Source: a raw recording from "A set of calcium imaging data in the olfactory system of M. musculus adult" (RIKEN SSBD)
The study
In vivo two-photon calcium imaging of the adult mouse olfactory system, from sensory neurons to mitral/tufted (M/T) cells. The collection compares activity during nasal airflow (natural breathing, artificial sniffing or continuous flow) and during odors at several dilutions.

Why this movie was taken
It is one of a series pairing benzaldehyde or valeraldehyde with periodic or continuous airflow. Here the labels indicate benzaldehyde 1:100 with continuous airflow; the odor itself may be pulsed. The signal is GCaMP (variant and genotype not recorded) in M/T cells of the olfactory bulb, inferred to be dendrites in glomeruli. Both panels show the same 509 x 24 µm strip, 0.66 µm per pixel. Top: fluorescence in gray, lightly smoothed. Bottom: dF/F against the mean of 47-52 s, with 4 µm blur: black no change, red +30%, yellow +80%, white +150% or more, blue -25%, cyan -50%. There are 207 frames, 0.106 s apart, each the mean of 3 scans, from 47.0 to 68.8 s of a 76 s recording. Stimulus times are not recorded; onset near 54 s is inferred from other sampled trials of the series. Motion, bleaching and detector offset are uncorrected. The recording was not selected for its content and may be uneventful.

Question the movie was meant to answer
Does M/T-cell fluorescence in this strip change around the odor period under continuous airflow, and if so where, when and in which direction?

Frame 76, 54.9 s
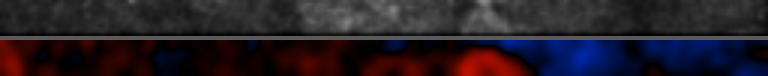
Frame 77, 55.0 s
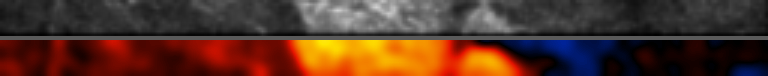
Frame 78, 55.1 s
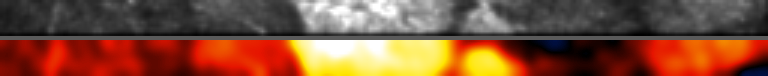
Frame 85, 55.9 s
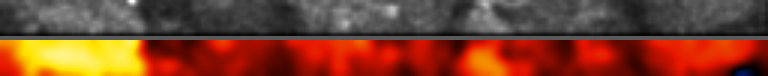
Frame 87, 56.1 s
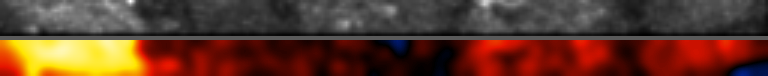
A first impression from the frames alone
Two tuft groups share one 0.6 s rhythm but peak about a third of a cycle apart. The far and compact patches are high when the near-end tufts are at their trough (56.9, 57.6, 58.7, 59.4, 60.5 s) and low when the near-end tufts burst (56.6, 57.8, 59.6, 60.8 s). The two early patches lie on opposite sides of an almost unresponsive domain, so phase is not set by distance along the strip. A fixed lead of about 0.2 s over roughly ten cycles could be a timing code inherited from receptor-specific input latency, or inhibition could delay one group. Indicator lag is common to all groups and should not create the offset unless kinetics differ by cell type.

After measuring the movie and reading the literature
Neighbouring odor-map patches pulse at different odor-dependent phases
In one strip of a mouse's olfactory bulb, two patches of output-cell dendrites peaked before a third in all ten 0.6-second cycles of a benzaldehyde response, by about 0.2 seconds after the first cycle, whereas with a second odor the same patches followed it slightly.

What could not be tested comes first. There are no native scan-rate traces, no recordings of sensory terminals, and no breathing or odor sensor. The cause of the offset is therefore open, and all counts come from one strip, probably of one animal.

The observation is real. In movie 145, compact and far patches peak before the near-end patch in 10 of 10 cycles each. All follow one 0.602 s rhythm, with mean leads of 204 and 249 ms, while the mid patch keeps the near phase. Phase is flat within a patch and steps at borders, as separate glomeruli would give. Shifting the ROIs, splitting rows, lateral motion and simulated three-scan averaging do not change this. Averaging and excerpting could not have produced it, since every patch shares the same frames.

Three results narrow the claim. The lead is not constant: at first onset far leads by 100 ms, later by about 250 ms, and first-cycle peaks differ by only 75-120 ms. Mid rises early in cycle 1 and joins the near phase afterwards. A 5-SD threshold even puts far after near in 145, because it favours the large near signal. The weak domain between compact and far has a third phase, so 'two groups' is a simplification.

It is a lead and not a rebound. Normalised to their own peaks, compact and far rise first in 3 of 3 benzaldehyde movies, and neither peaks after the last near burst in 145 or 144. In 147 the offset is near half a cycle, so the direction there rests on onset alone.

The order depends on odor. Compact and far are early in 3 of 3 benzaldehyde movies (145, 144, 147) and late by 37-93 ms in 3 of 3 valeraldehyde movies (148, 149, 150). That excludes a fixed delay from indicator, cell type or distance along the strip. Alignment to 145 is weaker in 149 and 150, so patch identity there is likely, not proven.

The best explanation is patch- and odor-specific response phase locked to the imposed rhythm. Input latency may contribute, because order is present at onset. It cannot be the whole account as a constant, because the lead grows and mid changes phase. Inhibition, adaptation and changing input remain possible; a timing code used by the animal is untested.

This is not new in kind. The nearest paper I opened, PMC8059884, shows latency and waveform that differ between glomeruli for one odorant, and between odorants for one glomerulus. The probable source, Iwata and colleagues 2017, is titled for phase coding of odor identity; I could not open it or check its figures. What is left is this strip's values and the growth of the lead after cycle 1. Solid, but ordinary.

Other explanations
1. Compact/far peak as a delayed rebound after near. Against: both rise before near at first onset in 3 of 3 benzaldehyde movies, and neither peaks after the last near burst in 145 or 144 (2 of 2). In 147 far peaks do follow, but 147 has an airflow rhythm then, so the test is not usable there. 4%.
2. Inhibition or adaptation alone makes compact/far look early. For: far lead grows after cycle 1 and mid changes phase. Against: compact half-rise already leads by 190-230 ms at onset. Sole cause 10%; contributor about 60%.
3. Fixed patch-specific indicator or cell-type kinetics. Against: order reverses with odor, 3 of 3 against 3 of 3. 2%.
4. Motion, crosstalk, frame averaging or display. Lateral motion at the rhythm is 0.05-0.23 display px in all six movies; 3-scan averaging recovers 0-250 ms leads within 1 ms, SD about 10 ms. 1%.
5. Spontaneous or breathing rhythm. Against: no such rhythm before or after odor in 145 and 144. 2%.

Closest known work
PMC8059884 (nearest, opened in passages). Same: glomeruli activated by one odorant differ in onset latency and rise, one glomerulus differs between odorants, and relative latencies match between glutamate input and M/T calcium. Differs: inhalation-linked glutamate and jRGECO1a signals, not pulses at 0.6 s in continuous airflow; no per-cycle half-cycle offset seen in the passages read.
Iwata et al. 2017 (no PMC id found, not opened): probable source; claim known from its title and from PMC12506969 (opened in passages).
PMC6397951 (opened in passages): glomerulus-specific onsets over about 150 ms, in juxtaglomerular cells.
PMC6597857 (opened in passages): varied inhalation-linked latency and peak time in M/T cells.
PMC9145232 (opened in passages): M/T electrophysiology with fluctuating odor pulses.
PMC3610170 (only a reference passage returned): abstract reports sniff-timed M/T dynamics.
LEFT AS NEW: only the values in this strip, and the growth of the lead after cycle 1; no new kind of effect.

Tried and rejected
- Rebound: rejected in 145 and 144 by onset order and no later peak.
- Fixed patch kinetics: reversed by valeraldehyde.
- Motion: the first estimate failed in 147 (SD 113 px, registration jumps); redone with a limited search, lateral SD is 0.25-0.58 px in all six. No frames were registered before the phase fits.
- Saturation: 0 clipped near pixels in 145, 144, 147 and 148; up to 11% in 149; the 150 line was cut off in the output.
- Hand ROIs: +/-12 px shifts change little.
- 5-SD threshold onsets: replaced by onsets normalised to each patch's own peak, because the threshold favours large signals; both are reported.
- Peak lists in a check contain small pre-response peaks (near in 144 and 147 at 54.6 s; compact in 145 at 54.5 s), which inflate some SDs.
- Not runnable: native scan-rate traces, sensory terminals, odor sensor, respiration.

